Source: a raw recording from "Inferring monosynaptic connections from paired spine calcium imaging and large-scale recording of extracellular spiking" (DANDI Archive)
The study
The authors grew embryonic Wistar rat cortical neurons on microelectrode arrays of 26,400 electrodes and imaged calcium in dendrites and spines while about 1,000 electrodes recorded spiking across the network. They ask whether the neuron driving a given spine can be identified by matching the spine's calcium signal to the spike trains.

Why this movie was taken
It is one of many paired recordings, not chosen for what it shows, and may be uneventful. It shows culture 2763 with spontaneous activity; no stimulus or drug is recorded. One grey panel shows the whole field in a single spinning-disk confocal plane. The calcium indicator is not named; cell bodies, dendrites and spines brighten when calcium rises. Any faint regular grid is the chip's electrodes. Fifty sorted units were recorded simultaneously, not necessarily from the cells in view. Imaging ran at 9.8 frames/s; three raw frames are averaged per movie frame (about 0.31 s apart), so brief events are blurred. The clip is an excerpt (raw frames 598-1137 of 1200), 180 frames from 0 to 54.92 s, binned 2x2, with fixed contrast and gamma 0.6. Motion and bleaching are uncorrected. Scale is not recorded; the picture may be rotated or mirrored.

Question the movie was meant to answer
Does fluorescence change in cell bodies, dendrites or spines during spontaneous activity, and if so where and when?

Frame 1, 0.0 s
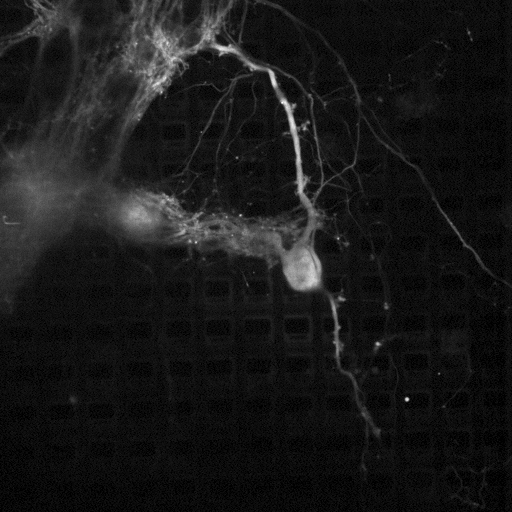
A rat cortical neuron dominates this culture on the electrode array. Its rounded soma sends a thick dendrite away from one pole and a thinner one from the other, both carrying small protrusions that are probably spines. A bundle of neurites links it to a second, blurred soma beside a diffuse mass, probably a cell clump lying outside the confocal plane. Long, thin, smooth processes crossing open ground are probably axons.

In cortical neurons generally, glutamate released onto a spine opens AMPA and NMDA receptors, and calcium entering through the NMDA receptors stays largely confined to that spine. When the cell fires, spikes travelling back into the dendrites open voltage-gated calcium channels, raising calcium across soma and dendrites together. Pumps and exchangers then clear it over tenths of a second to seconds. The recording asks which pattern spontaneous activity produces here, so that spine signals can be matched to spikes from candidate presynaptic neurons.

The main neuron looks intact, with continuous, unbeaded main dendrites. Its soma and thick dendrite are bright, but one frame cannot separate high calcium from abundant indicator or greater thickness in focus. Whether the cell is resting or active must come from changes against this baseline.

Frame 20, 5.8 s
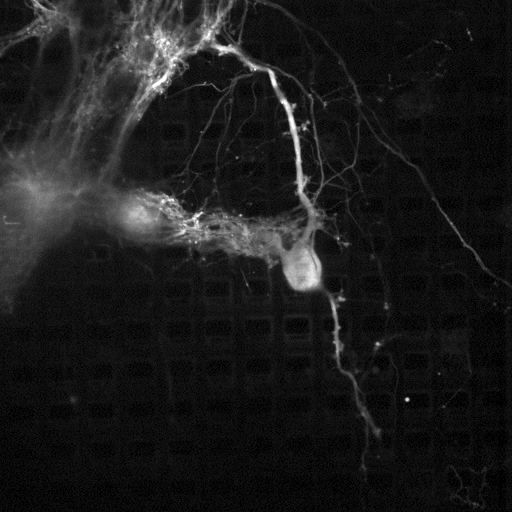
The culture is already active before its first wide event, and the imaged cells are recruited unevenly. At 0.3 s the main neuron's soma and dendrites are raised by roughly a tenth to a fifth, then decline, just after the electrodes record a burst of spikes. At 2.1 s the second soma rises by about 40% with the cell mass, the inter-soma bundle and the upper tangle, while the main neuron stays nearly flat. By 5.8 s calcium rises within one step in the tangle, the strand from there to the cell mass, the bundle, the clump and a thin side branch near the thick dendrite, as the electrodes again peak. That fits a network burst, in which recurrent excitation makes cells spike and opens voltage-gated calcium channels. A focus shift is less likely, because outlines and spines look unchanged.

The main neuron does join at 5.8 s: its soma gains about a quarter and its descending dendrite about 40%, easily overlooked on their bright resting signal. The side branch nearly doubles, and the long axon-like process rises only slightly. A large electrode peak at 4.3 s has no counterpart here, so these cells sample only part of the active network. A resolvable spine-only signal is not evident.

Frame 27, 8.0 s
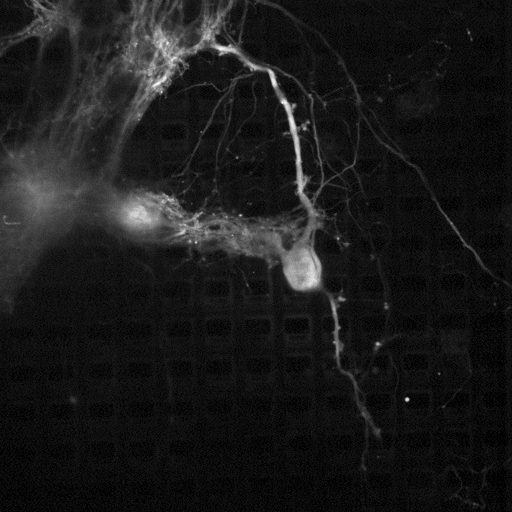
Two overlapping waves of firing follow before calcium has cleared from the first event, and they favour different cells. Calcium falls by 6.1 s, is climbing again at 6.4 s and peaks in the main neuron at 6.7 s: its soma rises by about two thirds, and its descending dendrite roughly doubles. That shared rise on both sides of the cell fits spikes travelling back into the dendrites and opening voltage-gated calcium channels, though dendritic depolarization by strong synaptic input could contribute.

By 7.1 s the main neuron is already falling, whereas the second soma climbs from about 60% to 120% above rest, and the cell mass and the processes beside it stay high. The electrodes record separate peaks at about 6.5 and 7.1 s, so the late rise is better explained by a second wave that drives the second neuron than by slow filling of a large soma. The main neuron has lost most of its extra calcium by 7.7 s, while the second soma, which holds its peak to 7.4 s, is still raised by half at 8.0 s. Pumps and exchangers probably drive both declines. Spines brighten with their parent dendrite, so no isolated synaptic signal can be separated.

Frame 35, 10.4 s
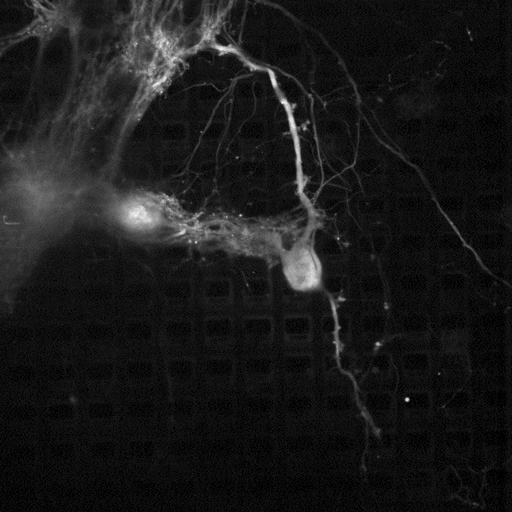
The second neuron recovers and then fires again, with only a weak response from the main neuron. Its somatic calcium falls gradually from 8.0 to 9.5 s, as expected when pumps and exchangers outpace entry, then more than doubles within one step by 9.8 s, as the electrodes record a population peak. Short processes and a tapering process beside this soma, the inter-soma bundle, the cell mass and the strand to the upper tangle brighten with it, and mostly fade by 10.1-10.4 s. The second soma holds its peak through 10.1 s, so it probably went on firing after its neighbours stopped. Spikes opening voltage-gated calcium channels are the likely cause.

The main neuron's soma gains only about a tenth and its descending dendrite a little under a fifth, consistent with very few spikes or with subthreshold dendritic depolarization. The remote fine arbor and the long axon-like process also rise a little, so activity was widespread but thin. Recruitment is therefore graded: the same network event can drive one cell hard and its neighbour barely. No spine-only signal is evident.

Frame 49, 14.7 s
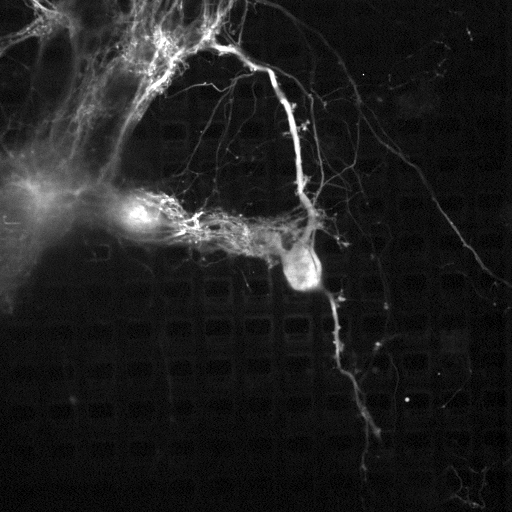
The second neuron fires once more without the main neuron, and then the whole network bursts. At 11.7 s the second soma roughly doubles with the tapering process beside it, the bundle and the strand, then declines through 14.1 s, while the main neuron's soma and dendrites stay flat. In that silence one cluster of protrusions on the descending dendrite brightens by about a fifth and fades over two further steps, with the shaft beside it unchanged. This could be synaptic calcium entering through NMDA receptors, though a crossing neurite of the active cells would look the same.

A broad burst is under way at 14.4 s and peaks at 14.7 s. The main neuron is recruited early: its descending dendrite has already made more than half of its rise at 14.4 s, when the cell mass and second soma have made a quarter to a third. At the peak its soma is up by more than half and its descending dendrite by about 90%, fitting recurrent excitation driving spikes that open voltage-gated calcium channels. The lull may have let vesicle pools recover and slow potassium currents fade, but calcium imaging cannot test this. The long axon-like process rises by less than a fifth, and during the burst spines cannot be separated from their bright parent dendrite.

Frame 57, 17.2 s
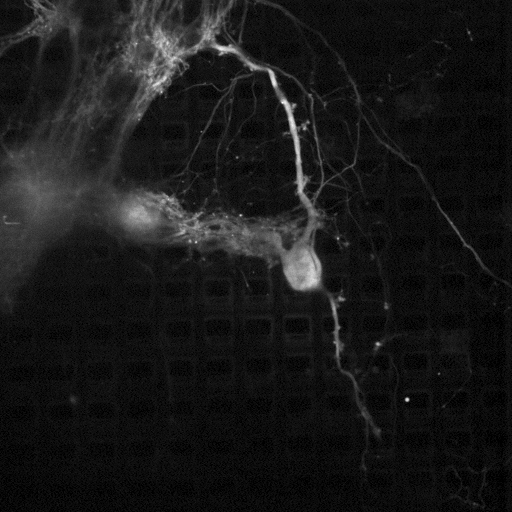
The network falls silent after the broad burst, with no population peak on the electrodes, and its cells clear the calcium that entered. The fine neurites recover fastest: the strand from the upper tangle to the cell mass and the bright processes beside the second soma lose more than half of their signal between 14.7 and 15.0 s, then dim more slowly to about 16 s. The main neuron clears just as readily: its soma falls from more than half above rest to less than a quarter by 15.0 s, and its thick dendrite drops by about two thirds. The second soma, which rose further, declines more gradually and is still fading at 16-17 s. Structures stay sharp and in place throughout, so a focus shift is unlikely to explain the loss.

Pumps and exchangers in the plasma membrane and endoplasmic reticulum probably drive this recovery, faster where membrane is plentiful per volume, although the indicator's own unbinding also shapes the decay. The second soma shows no late rise, so its firing probably stopped promptly. Small puncta along the inter-soma bundle stand out as it dims, but stay steady, giving no evidence of synaptic calcium events.

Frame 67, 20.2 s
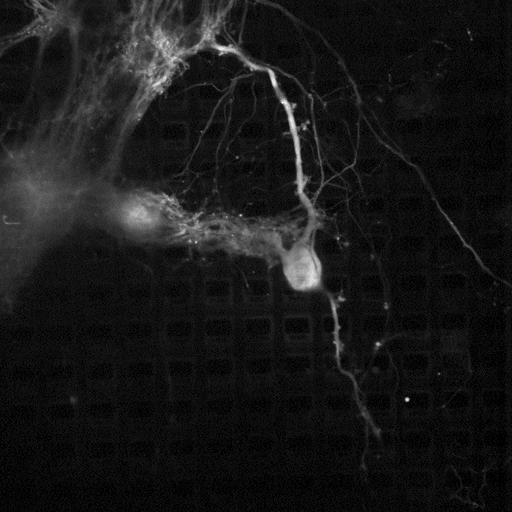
The network fires another broad burst, and the main neuron is strongly recruited on both sides of its soma. Within one step, by 17.5 s, as the electrodes record one of their larger peaks, calcium rises together in both somata, both main dendrites, the upper tangle, the strand to the cell mass and the inter-soma bundle. The descending dendrite reaches more than three and a half times its resting signal, far above its rise at 14.7 s, so the main neuron probably fired many more spikes, opening voltage-gated calcium channels throughout. Its soma reaches the display limit. The long axon-like process and the remote arbor now respond clearly, the former by about three quarters, so the cells that own them joined too. The thin side branch responds less than at 14.7 s, showing that recruitment varies from burst to burst.

Recovery starts by 17.8 s: fine neurites and the descending dendrite have lost about half of their signal or more, and the thick dendrite follows. Both somata decline at a similar pace, losing roughly 25-30% of what remains at each step, and are still raised by a fifth to a third at 19.3 s. Nothing re-ignites through 20.2 s. Spines beside the thick dendrite brighten and fade with it, so synaptic calcium cannot be separated from spike-driven entry.

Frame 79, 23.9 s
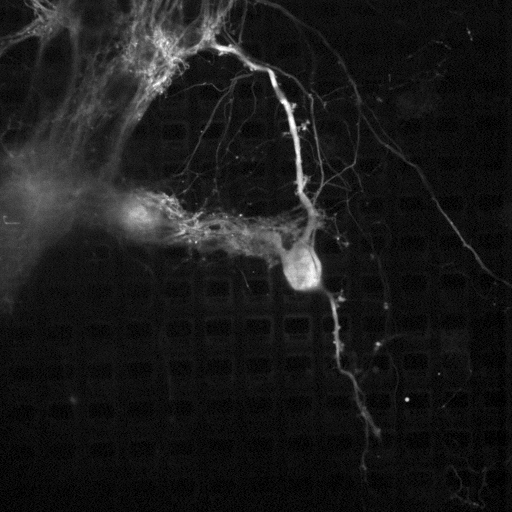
The network fires another broad burst, and the main neuron then fires again on its own terms. By 20.6 s calcium rises together in both somata, both main dendrites, the upper tangle, the strand, the cell mass and the inter-soma bundle. The descending dendrite, which stays largely below the display limit, rises about as much as at 17.5 s, so the main neuron's recruitment was probably similar. Its soma and thick dendrite reach the limit. The long axon-like process joins again.

Clearance is under way when, at 22.1 s, calcium jumps again in the main neuron's soma, thick dendrite and descending dendrite and in fibres of the upper tangle, as the electrodes show a separate peak. The second soma keeps dimming. The main neuron therefore spikes in a partial event that leaves the second neuron out, the reverse of the events near 10 and 12 s, so the two cells must receive partly different excitation. Most of the neurite signal is gone by 23.3 s.

At 23.9 s the main neuron rises once more, its descending dendrite by nearly half, with the tangle, strand and mass: the start of the next event. Broad bursts at 14.7, 17.5 and 20.6 s came about 3 s apart, a spacing that may reflect recovery of vesicle pools and excitability. Spines still follow their parent dendrite.

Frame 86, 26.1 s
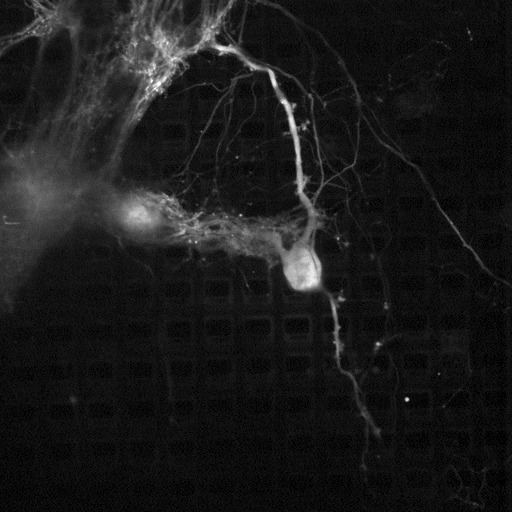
The network fires its strongest burst so far, and the main neuron is recruited on both sides of its soma. The rise begun at 23.9 s surges by 24.2 s in both somata, the thick and descending dendrites, the tangle, the cell mass and the inter-soma bundle. The descending dendrite reaches about four times its resting signal, and the mass, strand and bundle also exceed their earlier peaks. Spikes opening voltage-gated calcium channels best explain this cell-wide rise. Both somata and the thick dendrite reach the display limit, hiding their true peaks.

Clearance differs between compartments: the descending dendrite and bundle lose about two thirds or more of their signal by 24.5 s, while both somata are still raised by about 70% at 25.2 s. Fibres in the tangle and the strand then brighten again at 25.5-25.8 s, as does a faint process below the second soma, just after the electrodes record another peak. Both somata and both main dendrites simply continue to decline. This is another set of cells firing locally, different from the event at 22.1 s, when the main neuron took part.

The burst follows the last by about 3.6 s, still compatible with a recovery-limited rhythm, though the partial events in between show that the network was not simply refractory. Spines brighten with their parent dendrite.

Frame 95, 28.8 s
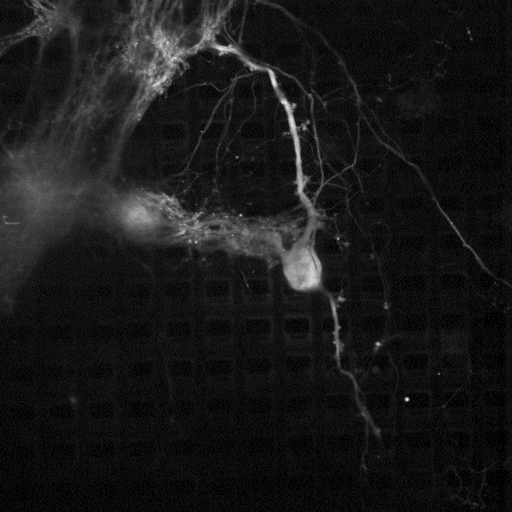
The imaged network stays quiet and its cells finish clearing calcium. The fibres in the upper tangle that fired again after the last burst lose their extra signal by 27.0 s, and the faint process below the second soma fades almost into the background. Both somata decline together over the whole interval, from roughly a quarter above rest to near rest by 28-28.8 s, while the main neuron's dendrites clear sooner. The main soma, unlike its dendrites, is thus as slow as the second, as expected where volume is large relative to membrane. Pumps and exchangers probably outpace entry throughout. The electrodes show only a minor peak near 26.8 s, and nothing visible answers it.

The burst expected near 27.3 s did not appear: at least 4.6 s have passed since the last one, so the 3 s spacing is not a fixed rhythm. The strongest burst may have left vesicle pools more depleted or potassium currents more active, prolonging recovery, but chance failure to ignite would look the same. No spine brightens independently in this lull, when a synaptic signal would be easiest to separate from its dendrite.

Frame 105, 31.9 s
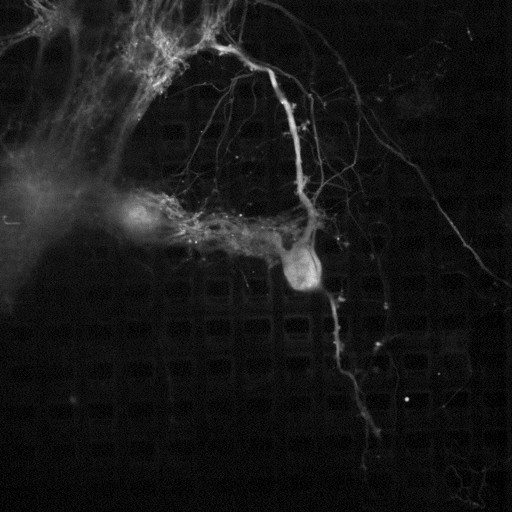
An intermediate event breaks the lull, and it includes the main neuron. Within one step, by 29.1 s, as the electrodes peak, calcium jumps in the second soma, the cell mass, the strand, the inter-soma bundle and tangle fibres. The short processes beside the second soma roughly triple, and the thin side branch near the thick dendrite more than doubles. The main neuron's soma rises by about 40% and its descending dendrite by about half, together on both sides of the cell, which fits a few back-propagating spikes opening voltage-gated calcium channels. The long axon-like process barely responds. The event therefore reached many of the imaged cells but drove the main neuron far less than the broad burst before it.

Recovery is quick: the main neuron has lost most of its signal by 29.5 s, the strand follows, and the second soma fades through about 31 s as pumps and exchangers outpace entry. A slight, brief rise in the side branch at 31.3 s, close to a small electrode peak, suggests its cell fired almost alone. No full-size burst has appeared for more than 7 s. Firing that spreads but stays small fits reduced excitability or depleted vesicle pools, though a weak trigger would do the same. No spine brightens alone.

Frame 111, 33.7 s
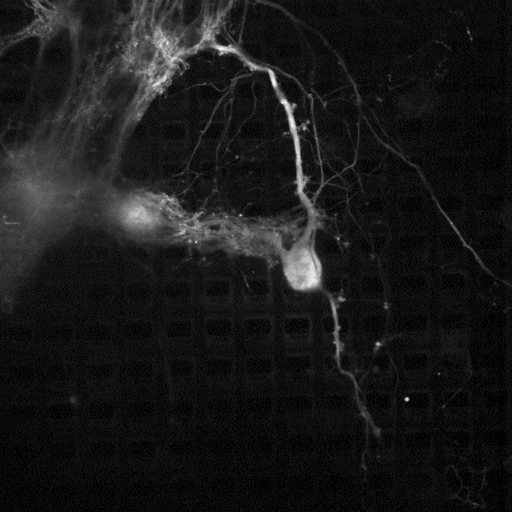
The network ends its 8 s without a full-size burst, and the main neuron is again recruited on both sides of its soma. Within one step, by 32.2 s, calcium surges in both somata, the thick and descending dendrites, the tangle, the cell mass and the inter-soma bundle, while the electrodes record their largest peak yet. The burst recruits a different balance of cells from the one at 24.2 s: the long axon-like process roughly doubles, its largest response so far, and the remote arbor is at least as strong, but the descending dendrite, the bundle and the thin side branch rise less. Somata and thick dendrite reach the display limit and cannot be ranked. Recovered vesicle pools and excitability probably helped, but the 24.2 s burst was strong after only 3.6 s, so rest alone does not set burst size.

Clearance then runs fast before slowing. The axon-like process stays near its peak at 32.5 s, so its cell probably kept firing, while other fine neurites are already falling; the thick dendrite stays bright longer. By 33.7 s most neurites are near their starting level, but both somata remain raised by about a quarter. No re-firing is clear. Spines flare and fade with the dendrite, again masking any synaptic component.

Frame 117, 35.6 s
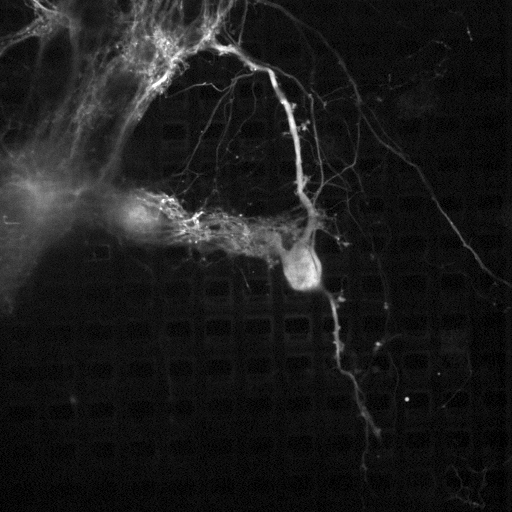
A partial event relights the field, and this time the main neuron answers more than the second neuron does. Until 35.3 s cells only finish clearing: both somata fall from about a quarter above rest almost to rest. Within one step, by 35.6 s, as the electrodes peak, short processes beside the second soma roughly triple, and parts of the inter-soma bundle, a fibre in the upper tangle, the strand, the cell mass and a thin side branch below the thick dendrite flare with them.

The main neuron's soma rises by about a quarter and both of its dendrites by about a third, a shared change that fits a few spikes travelling back into the dendrites and opening voltage-gated calcium channels. The second soma gains less, and some of that may be light from the flaring processes around it. Those short processes therefore probably belong to other cells rather than to the second neuron. The event comes about 3.4 s after the last broad burst but is much smaller, and the long axon-like process hardly joins. Whether it spreads further is still open. The flare spans whole processes, not single spines.

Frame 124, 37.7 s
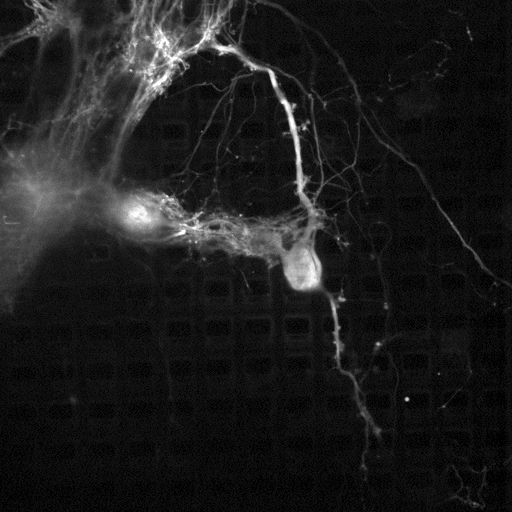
The flare at 35.6 s fades without spreading, and about two seconds later a different mix of cells fires. The short processes beside the second soma, the tangle fibre, the thin side branch and the main neuron are all dimming by 35.9 s and near rest by 36.8 s.

Calcium starts up again at 37.4 s and peaks at 37.7 s with the electrodes. The second soma now doubles, together with a short tapering process beside it that is probably its own dendrite, many tangle fibres, the strand and the cell mass. The remote arbor and the long axon-like process respond as well. The main neuron takes part modestly: its soma rises by about a third and its descending dendrite by nearly half. The dendrite has made about half of that rise by 37.4 s, when the second soma has made less than a quarter, so the main neuron was probably among the earlier cells to fire. Spikes opening voltage-gated calcium channels best explain these rises. The side branch that flared at 35.6 s stays comparatively dim, so recruitment differs between the two events. No spine brightens alone.

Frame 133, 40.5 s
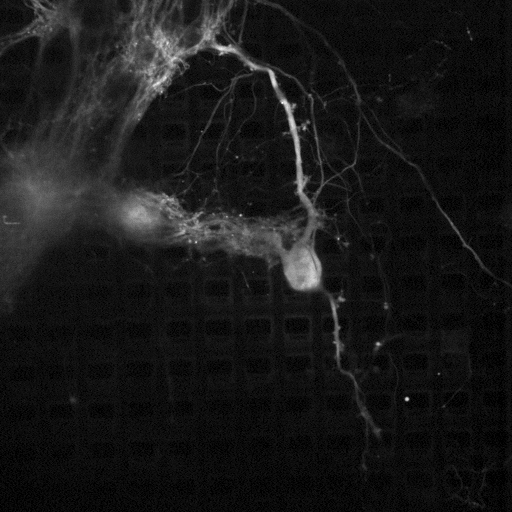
Partly separate groups of cells take turns firing, with no broad burst. The 37.7 s event peaks near its onset: by 38.0 s the tapering process beside the second soma, the tangle fibres and the strand have lost much of their signal, the main neuron has fallen to about a tenth above rest, and the second soma clears more gradually.

At 39.0 s the short processes beside the second soma roughly triple, with the side branch below the thick dendrite, one tangle fibre, the strand and the cell mass. The tapering process and second soma rise only slightly, and the main neuron's soma and dendrites stay flat. In the smaller events so far the tapering process has followed the second soma, supporting it as that cell's dendrite, whereas the short processes and side branch flare together, probably as parts of another cell or group in the clump. A thin process beside the main neuron's soma doubles with this group.

During the same step a patch around protrusions on the descending dendrite brightens and lasts two steps, the protrusion itself by about a quarter, while the shaft on either side stays flat. It could be synaptic calcium entering through NMDA receptors in response to that group, but a crossing neurite of the same group would look alike. The culture is quieter at 40.5 s.

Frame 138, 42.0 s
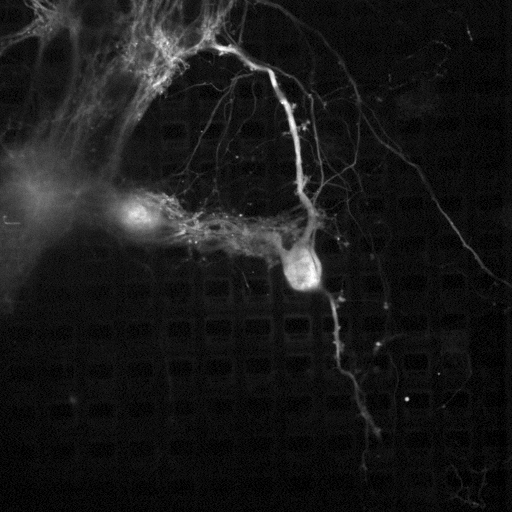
The network now fires together in a broad burst, 8.6 s after the last one, bringing in the groups that had been taking turns. Within one step, by 40.8 s, calcium surges in both somata, both of the main neuron's dendrites, the tangle, the strand, the cell mass and the inter-soma bundle. The short processes and the tapering process beside the second soma flare together, and a remote fine arbor beyond the descending dendrite brightens too. Shared excitation probably synchronized these groups, with spikes opening voltage-gated calcium channels. The earlier local firing neither ignited the network promptly nor prevented this burst; whether it helped build excitability is unclear.

Clearance again depends on compartment. Fine neurites lose much of their signal by 41.1 s, the descending dendrite fades soon after, and the thick dendrite stays bright through 41.4 s. Both somata remain above their starting level at 42.0 s, through slower clearance or a few late spikes. Spines still follow their parent dendrite.

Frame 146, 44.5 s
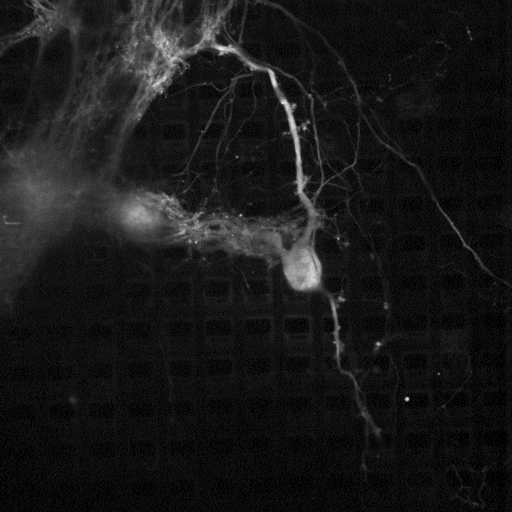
The imaged cells stay mostly quiet after the broad burst while they clear the remaining calcium. Both somata dim together from 42.0 to about 44 s, the second from a higher level and the main neuron from about 40% above rest; the thick dendrite clears a little faster. The smooth course makes slow clearance likelier than late spikes for their raised calcium at 42.0 s. Pumps and exchangers probably drive this tail, with calcium-binding proteins and the indicator itself slowing it.

The wider culture is not silent: the electrodes record a sizeable peak at 43.7 s. By 43.9 s it shows here only as slight rises of up to a fifth in the remote arbor and the thin side branch, with a still smaller step in the main neuron and tangle, while the second soma keeps fading. Most of the neurons that fired then must lie outside this field or plane. The short and tapering processes beside the second soma do not flare, so the local groups that took turns before the burst were not drawn in. Shared depression of vesicle pools or lingering potassium currents could be holding them down, but weak connections to the cells that fired would do the same. No spine brightens alone.

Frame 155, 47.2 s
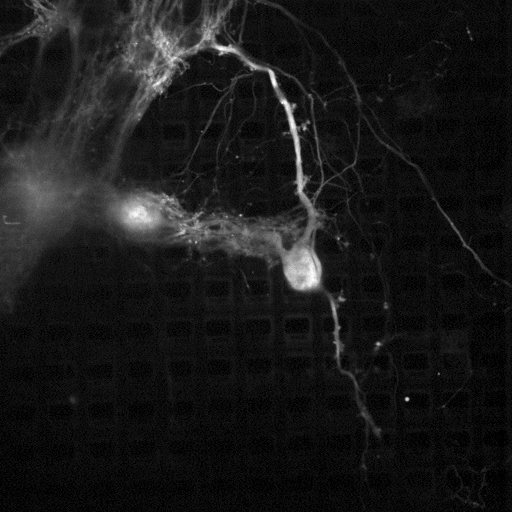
A partial event breaks the quiet, and a broad burst follows about a second later. By 44.8 s, with an electrode peak, calcium jumps in the second soma, the short and tapering processes beside it, parts of the inter-soma bundle, the tangle, the strand and the cell mass. The main neuron rises only by a little over a tenth. Neurites are nearly back to rest by 45.4 s, though the second soma is still raised by about half. By 46.0 s the whole field surges, including both of the main neuron's dendrites, its soma, the long axon-like process and the remote arbor. The partial event may have primed the burst through lingering NMDA current or facilitated release, but earlier ones at 35.6 and 37.7 s did not ignite it promptly, so chance remains possible.

The descending dendrite and other neurites are falling at 46.3 s, while the second soma edges higher and the main soma stays at the display limit. Slower filling of large volumes, continued spiking or a burst that began partway through the 46.0 s frame would explain this lag. By 47.2 s most of the neurite signal has cleared, leaving the main soma raised by about 40% and the second soma by about 80%. Spines flare with their dendrite.

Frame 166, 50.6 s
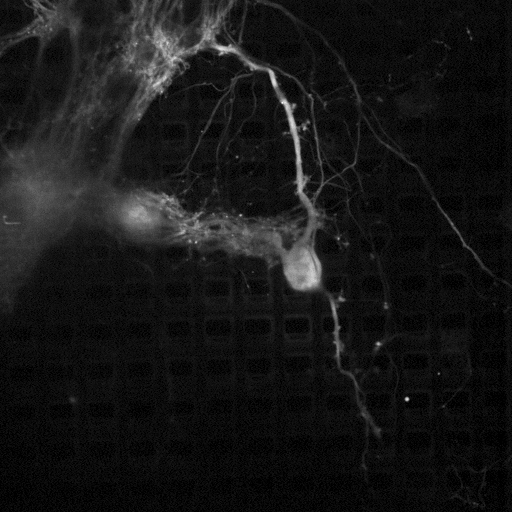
The network falls quiet after the 46.0 s burst, and its cells spend the interval clearing calcium. The second soma loses most: it dims clearly by 47.9-48.5 s, then more slowly to about 50 s. The main neuron's soma and thick dendrite fall more modestly. This smooth decline, without a new jump, fits pumps and exchangers outpacing entry, so the second soma's raised calcium at 47.2 s was probably a slow tail rather than renewed firing.

Neither local group flares again, and no broad burst has followed for 4.6 s. Residual calcium could keep calcium-activated potassium channels open and hold excitability down, alongside depleted vesicle pools. It cannot be an absolute block, because the network burst at 6.7 s before its calcium had fully cleared. By 50.6 s most of the tail is gone but the quiet persists, so slower recovery or chance must also be considered. No spine brightens alone.

